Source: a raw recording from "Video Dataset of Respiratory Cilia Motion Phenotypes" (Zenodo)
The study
Mouse trachea pieces under different temperatures, drugs or ACE2 manipulation were filmed at high speed to build a benchmark for computer analysis of ciliary motion, with beat frequency as a reference measure. Only the 14 control movies are available here, without masks or the frequency table.

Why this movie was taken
It is one of several control fields, not selected for any event. Live tracheal explant from BALB/c mice (6-10 weeks), in L-15 with 10% FBS, within 2 days of collection, at 22 C, ciliated edge seen from the side. No stimulus is recorded. Grey is label-free DIC (40x with extra 2.5x), one focal plane; no structures are labelled. 640 x 640 pixels, 0.0998 µm per pixel (64 µm wide). 125 frames, 8 ms apart, 0 to 0.992 s, based on the stated 250 frames/s. Raw frames were averaged in pairs, shrunk and stripe-corrected, without registration. The raw recording is dim, so stretched contrast amplifies noise. Small motionless dark specks are probably dust in the optics; faint lines are camera pattern (both inferred). The larynx direction is unknown.

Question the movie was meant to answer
What motion, if any, is visible along the tissue edge and in the fluid beside it, where, and with what timing and regularity?

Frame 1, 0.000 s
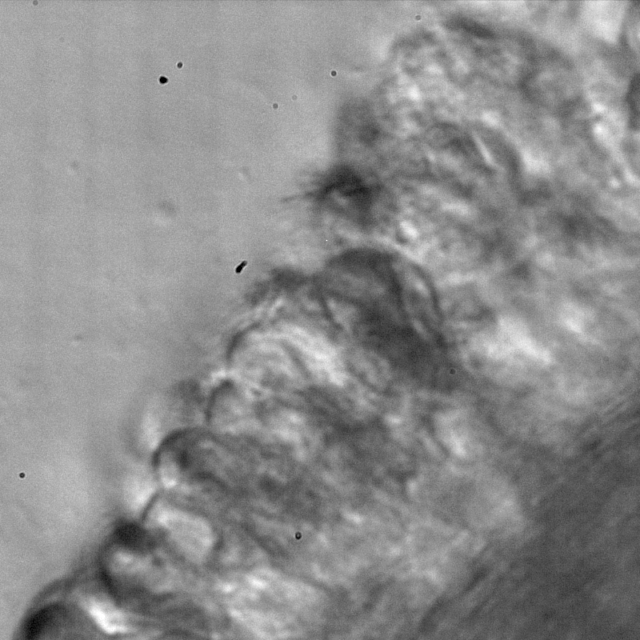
This is the living lining of a mouse trachea seen edge-on, with epithelium facing open culture medium. Such epithelium is known to mix multiciliated cells, dome-topped secretory cells and basal cells. Each multiciliated cell carries a couple of hundred motile cilia, in which ATP-driven dynein arms slide microtubule doublets past one another to bend the shaft. A fast effective stroke and a slower recovery stroke, offset between neighbours, push fluid and mucus along the airway. Medium has replaced the normal airway surface here, and 22 C should slow dynein below its body-temperature pace. As an untreated control, the explant tests how fast, how regularly and how widely its cilia beat; 8 ms sampling gives about twelve frames per cycle if they beat near 10 Hz.

At this instant, rounded apical domes several micrometres across bulge into the lumen along the lower edge, and are probably secretory cells. Higher up, one dark tuft sends fine hairs about 5 µm into the medium, a length that fits cilia, while soft hazy patches between the domes may be cilia out of focus or blurred by movement. The deeper, darker streaked band is probably connective tissue or cartilage. The epithelium keeps a continuous border, but one frame cannot show whether any cilium is beating.

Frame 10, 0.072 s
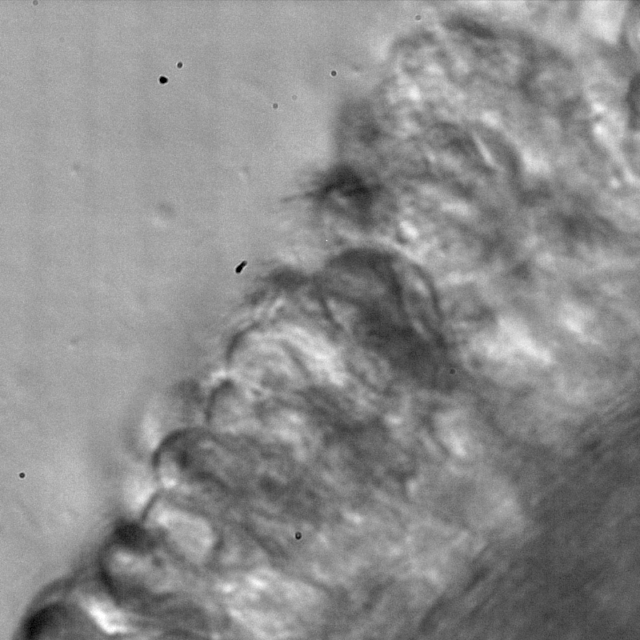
The cilia on the shoulder of the large dome are beating. They stand out into the lumen for the first 50 ms or so; then, between about 0.048 and 0.072 s, a fine dark line at the free margin of their fringe sweeps roughly 0.9 µm down toward the epithelial surface, at about 40 µm/s. The dome outlines and deeper tissue stay put, so the explant is not carrying the fringe. A directed sweep this fast fits dynein-driven bending of one cilium, or of a few moving together, far better than drifting or settling. One sweep gives neither a period nor which stroke is the effective one.

The dark tuft higher up behaves differently. Its hairs, including the longest one, keep the same posture, so these cilia are probably stationary or stuck together. Activity is therefore patchy along this edge.

In the medium, particles shift by only a few tenths of a micrometre and in different directions. That is compatible with Brownian motion and shows no coherent stream.

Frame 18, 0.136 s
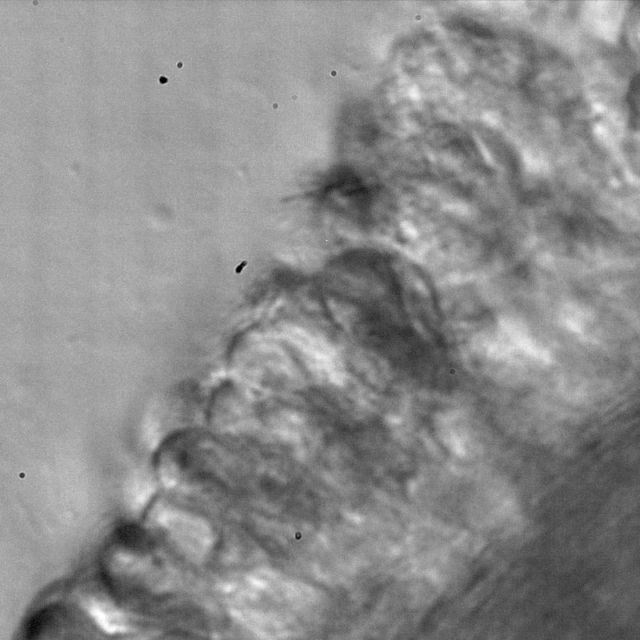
The cilia on the large dome's shoulder finish their sweep and then pause near the epithelial surface. Their dark margin merges with the fringe by about 0.085 s, stays down for roughly 50 ms, and is only starting to lift back toward the lumen at 0.136 s. The difference between the two ends of this interval is therefore small because the shafts were resting at one end of a stroke, not because they had stopped. Pauses between sweeps are part of many ciliary beat cycles; whether this one follows an effective or a recovery stroke cannot be told, because neither the larynx direction nor a driven flow is visible.

The upper tuft keeps its splayed posture, and its longest hair does not move. Dynein there is probably not producing productive bending, or the shafts are stuck together; the frames cannot tell which.

The domes hold their outlines, and faint particles in the medium wander by a few tenths of a micrometre without a shared direction, so no cilia-driven stream is evident near this edge.

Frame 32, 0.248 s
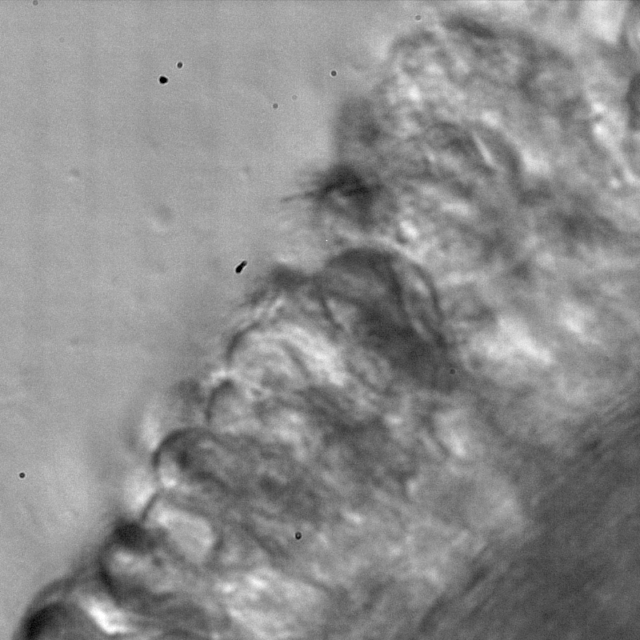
The cilia on the large dome's shoulder now complete a full beat cycle. Their dark margin lifts into the lumen at about 0.15 s, stays out for some 40 ms, then sweeps down again at about 0.21 s and is resting near the surface at 0.248 s. The previous downward sweep passed the same point at about 0.06 s, so this cycle lasted close to 0.15 s. Moving there and back along the same path is what repeated dynein-driven bending produces; a passive shift would not reverse itself so promptly.

The upper tuft keeps its splayed posture at every intermediate moment, its longest hair included, so a stroke that merely returned to its starting point is ruled out. Damaged or energy-depleted cells or shafts stuck together could explain this, but the movie cannot separate them.

Particles in the medium take steps of about 0.1 to 0.8 µm. Some go toward the lower end of the tissue, one toward the surface and one away from it, so they fit Brownian motion better than a shared stream driven by the fringe.

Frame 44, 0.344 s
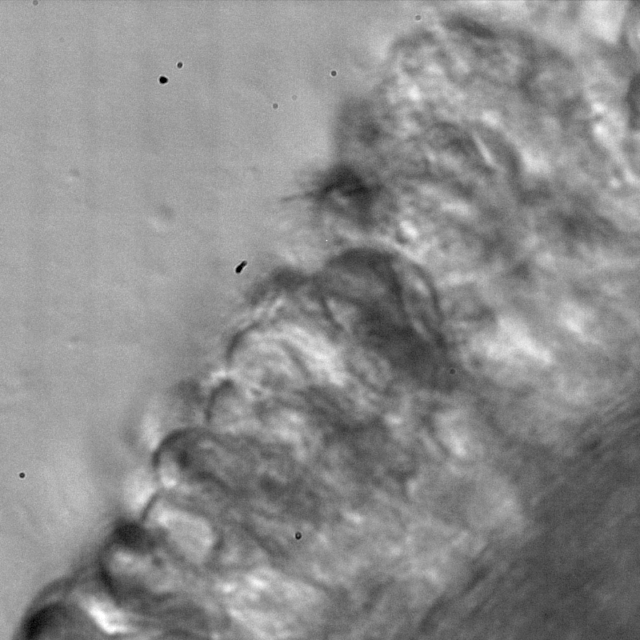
The cilia on the large dome's shoulder beat once more. Their dark margin lifts into the lumen at about 0.28 s, stays out for about 40 ms, and is already partway through the next downward sweep at 0.344 s, which is why the fringe looks broad at that moment. This downward sweep follows the last one by about 0.13 s, and the two upward strokes are also about 0.13 s apart, so the cells are cycling at nearly 8 Hz. Both strokes cover the same visible path in similar times, so a fast effective stroke cannot be told from a slower recovery stroke in this plane.

The upper tuft, by contrast, keeps its splayed posture throughout, so its cilia still show no bending.

In the medium, a faint particle near that tuft moves about 0.6 µm, mainly toward the tissue, while the others move 0.1 to 0.2 µm. These unequal steps favour Brownian or weak local movement over a steady cilia-driven stream.

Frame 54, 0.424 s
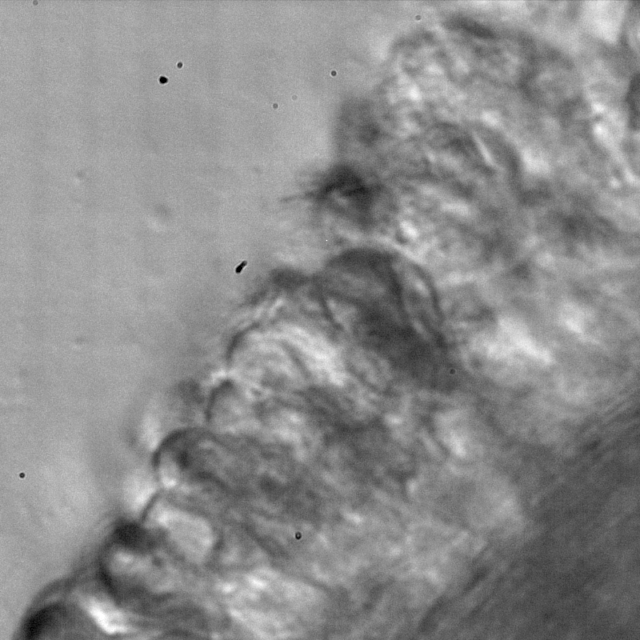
The cilia on the large dome's shoulder keep time. They finish the downward sweep by about 0.36 s, rest near the surface, and lift back into the lumen at about 0.405 s, so that by 0.424 s they stand away from the cell and the fringe over the neighbouring cell looks thinner. This upstroke follows the last by about 0.125 s. Regular repetition at this pace supports continuing dynein-driven beating and leaves passive swaying unlikely. The patch that beats is only about 7 µm long, so it may belong to a single multiciliated cell.

The upper tuft keeps its splayed posture, so its cilia still show no bending.

In the medium, one small particle shifts about 0.5 µm toward the tissue, while the larger hazy one moves roughly 0.25 µm, mostly away from it. Brownian steps fit this better than a uniform stream, and no particle rocks in step with the beat.

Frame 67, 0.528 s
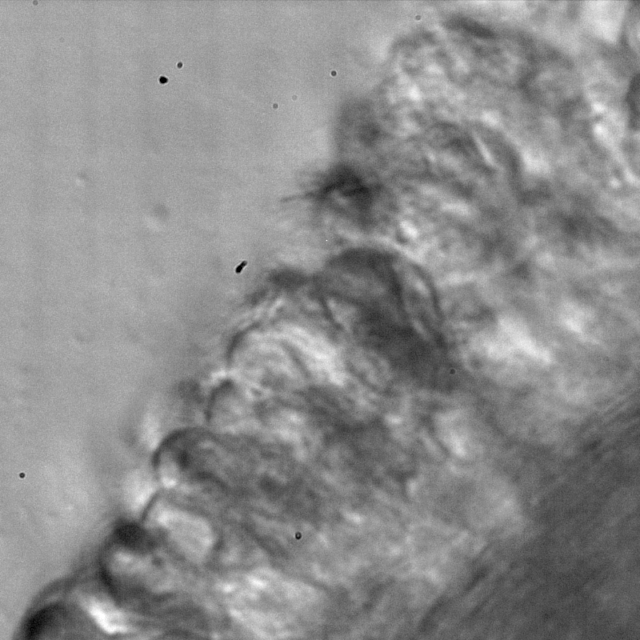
The cilia on the large dome's shoulder complete another cycle, sweeping down at about 0.46 s and lifting again at about 0.52 s. At 0.528 s they are back in the lumen, close to where they stood at 0.424 s, so the fringe looks similar at both ends although a whole beat lies between. The downstroke follows the last by about 0.11 s, one of the shorter cycles so far, against about 0.13 s for the one before. Variation of this size around a steady rhythm suggests active beating with some cycle-to-cycle irregularity.

The upper tuft stays splayed, its longest hair in place throughout, so its cilia still show no bending.

In the medium, particles take unequal steps of up to about 0.4 µm, and a short dark segment comes faintly into focus beside the lower domes. Nothing there gives a sign of a shared, cilia-driven stream.

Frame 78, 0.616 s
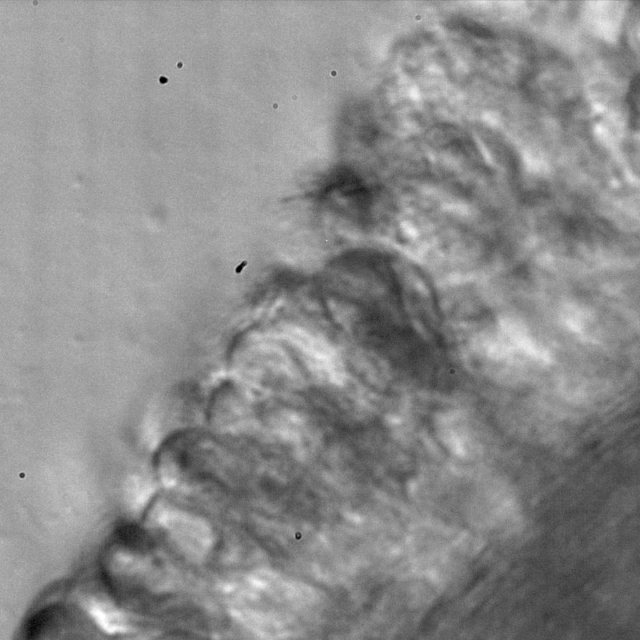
The cilia on the large dome's shoulder hold their lumenward posture until about 0.56 s, then sweep down at about 0.58 s and rest near the epithelial surface through 0.616 s. The step that spreads their fringe over the neighbouring cell is this downstroke. It follows the previous one by about 0.12 s, and it crosses the visible path, a little over 1 µm, in about 30 ms. The repeated sweep-and-pause pattern continues at nearly 8 Hz, as expected of cilia powered by dynein. The outlines of both cells hold still, so only the shafts are moving.

The upper tuft keeps its splayed posture, so its cilia still produce no visible bending. Particles in the medium move at most a few tenths of a micrometre and in no common direction, so the small beating patch drives no detectable stream.

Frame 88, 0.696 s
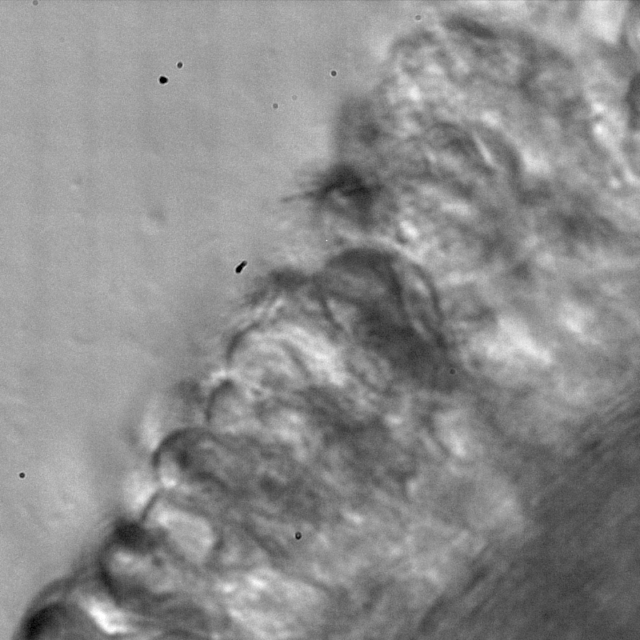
The cilia on the large dome's shoulder lift back into the lumen. After resting near the surface, their dark margin starts up at about 0.63 s, crosses the middle of its path at 0.65 s and is fully out by about 0.665 s, where it stays through 0.696 s. The compact patch and separate streaks seen then are therefore the raised posture. The upstroke passes mid-path as quickly as the downstrokes have, about 0.7 µm in 16 to 20 ms, so this is an active return rather than a slow relaxation. With matching stroke speeds in this plane, the effective stroke cannot be identified.

The upper tuft keeps its splayed posture, its longest hair still in place, so those cilia still produce no visible bending. The larger hazy particle and a smaller one in the medium shift only about 0.2 to 0.3 µm, within the range of earlier Brownian-like steps, with no sustained stream past the epithelium.

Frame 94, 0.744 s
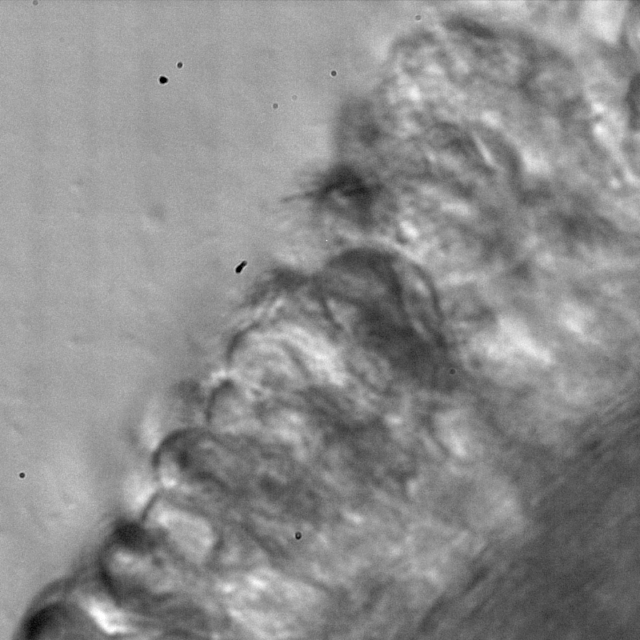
The cilia on the large dome's shoulder sweep down again. Their dark margin leaves its lumenward position at about 0.70 s, crosses mid-path near 0.717 s and reaches the epithelial surface by about 0.73 s, so the fringe over the neighbouring cell looks soft and continuous at 0.744 s. This is the sixth downstroke since the start. Successive ones are 0.11 to 0.15 s apart, on average about 0.13 s, which gives a beat near 7.6 Hz with modest variation from cycle to cycle. In other mouse tracheae at 22 to 24 C in similar medium, cilia beat at 12.6 ± 2.3 Hz (PMC4199259), so these run slowly.

The upper tuft remains splayed, with no visible bending. The larger hazy particle shifts only about 0.3 µm, another near the edge of the view moves about 0.6 µm toward the upper end, and the medium shows no shared stream that would indicate effective pumping.

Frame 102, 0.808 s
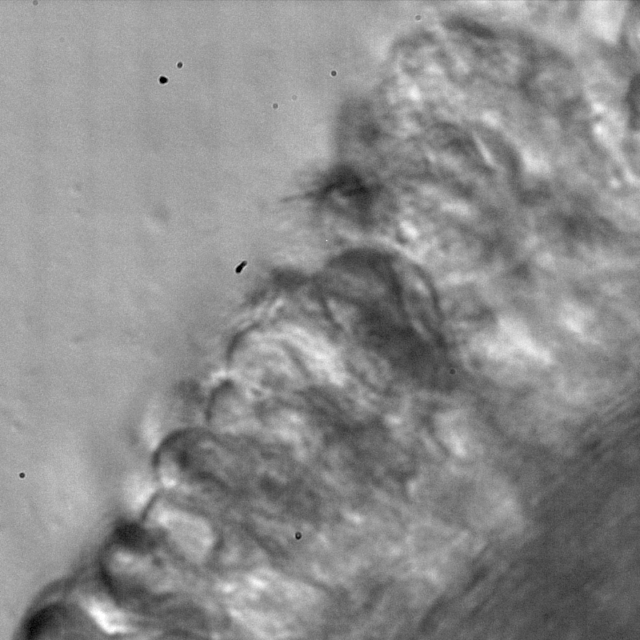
The cilia on the large dome's shoulder rest near the surface for about 40 ms and then lift into the lumen. Their dark margin leaves the surface at about 0.77 s, crosses mid-path near 0.787 s and is out by 0.80 s, leaving the compact dark patch and separate lower patch seen at 0.808 s. This upstroke takes about as long as the downstroke before it, so the return is another sharp stroke and not a gradual settling. It follows the previous upstroke by about 0.135 s, keeping the rhythm near 8 Hz. Both cells keep their outlines.

The upper tuft stays splayed, with no visible bending.

In the medium, the larger hazy particle shifts about 0.3 µm toward the tissue while a small one moves about 0.5 µm toward the lower end. Brownian motion or weak local flow could do this; there is no shared stream.

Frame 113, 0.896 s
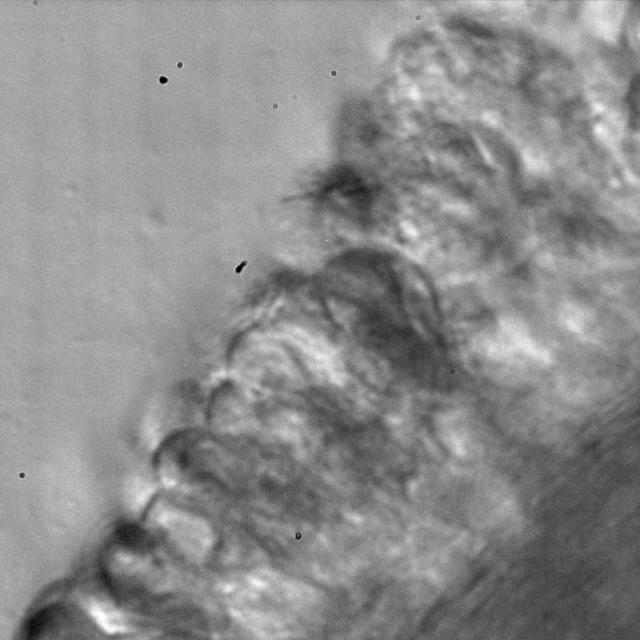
The cilia on the large dome's shoulder make another downstroke and then pause. Their dark margin sweeps from the lumen to the epithelial surface between about 0.83 and 0.86 s, crossing mid-path near 0.845 s, and stays down until the end of this interval, which is why the fringe looks like a steady soft band. The downstroke is as abrupt as the earlier ones and follows the last by about 0.13 s, so the rhythm has not weakened. The pause is part of each cycle rather than a sign that beating has stopped.

The upper tuft stays splayed, its longest hair in place, so those cilia still produce no visible bending.

In the medium, the larger hazy particle shifts about 0.35 µm and a small one about 0.5 µm, both somewhat away from the tissue and toward its lower end, while another goes about 0.7 µm toward the upper end. Opposed steps fit Brownian motion or weak local movement better than sustained ciliary pumping.

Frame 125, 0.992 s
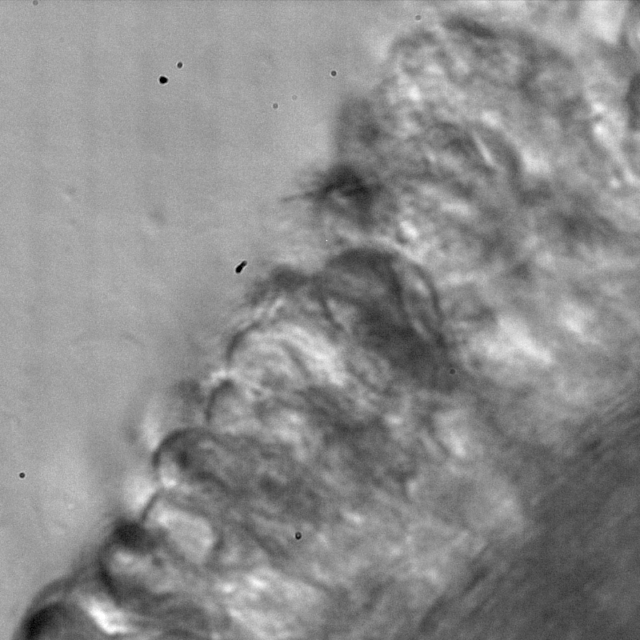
The cilia on the large dome's shoulder are still beating at the end. They lift into the lumen at about 0.92 s, stay out through roughly 0.98 s, and their dark margin may be starting another downstroke in the last frame. The upper tuft remains splayed, with no visible bending.

In the medium, a faint curved thread roughly 7 µm long becomes clearer. Its end nearer the tissue has been visible as a short segment since about 0.42 s and the particle at its other end since the start, so the thread is probably turning or drifting into focus without travelling far. It could be a shed cilium or a mucus strand. One small particle moves about 0.4 µm toward the lower end of the tissue while the larger hazy one barely shifts, so there is no shared stream.

Over the whole second, then, one patch about 7 µm long makes seven downstrokes and seven upstrokes, a beat of about 7.7 Hz with modest irregularity. Dynein-driven bending is the only likely cause. Such a small patch drives no evident flow in this focal plane; why the visible tuft nearby stays still is unknown, as is whether cilia beat elsewhere in the explant.

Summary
Multiciliated cells move airway fluid by dynein-driven bending of many cilia, with an effective and a recovery stroke offset between neighbours. In this control epithelium one small patch does beat. On the large dome's shoulder, a fringe about 7 µm long, perhaps a single cell's cilia, swept down toward the epithelial surface seven times in the second, at about 0.06, 0.21, 0.35, 0.46, 0.58, 0.72 and 0.84 s, and lifted back into the lumen after each sweep, last at about 0.92 s. Each stroke covered a little over 1 µm of visible path in about 30 ms, with a pause at either end. The cells held their outlines, so the explant was not shifting. The upper tuft kept its splayed posture throughout, its longest hair included. Particles in the medium moved unequally, and a faint curved thread came gradually into focus. Why most of the visible edge was quiet is unknown.

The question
Along the edge, clear motion is confined to the shoulder fringe, which beats at about 7.7 Hz. Downstrokes are 0.11 to 0.15 s apart, average 0.13 s, so the rhythm is steady with modest cycle-to-cycle variation. The posture is raised at 0.696 s and lowered at 0.744 s. Upstrokes and downstrokes take similar times in this plane, so neither can be named the effective stroke. The pace is below the 12.6 ± 2.3 Hz reported for mouse trachea at 22 to 24 C in similar medium (PMC4199259). The upper tuft shows no beat; a regular movement of even 0.05 µm in its longest hair would have shown. In the fluid, one small particle drifts about 2.4 µm toward the lower end, the larger hazy one moves about 1.2 µm, and another goes about 1.2 µm toward the upper end. About 30 tracked spots have no significant mean drift, so no shared stream is seen, although weak local flow is not excluded. Motion outside this focal plane is untested.

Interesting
1. A beating patch sits a few micrometres from a still tuft in the same medium and temperature, so bath conditions alone do not explain the stillness. Dynein may be inactive there, the cells damaged, or the shafts glued by mucus. I am confident of the contrast, not the cause. Viability staining, mucus washing, warming to 37 C, or ATP added to permeabilized cilia could separate these.

2. The two strokes look equally fast, although airway cilia usually pair an effective stroke with a different recovery stroke. The beat plane may be tilted to the view, only part of the shaft may be in focus, or the waveform may be abnormal. Confidence in the similar timing is moderate, since 8 ms sampling gives only a few points per stroke. Faster filming, focal stacks and a view from above would tell.

3. One small particle drifts in a fairly consistent direction. It could be weak flow, bath drift or sinking, or a long Brownian excursion, the last made plausible by another particle moving the opposite way. Confidence in directed flow is low. Tracking many tracer beads at several distances from the edge, with a cilia-free control, would test it.

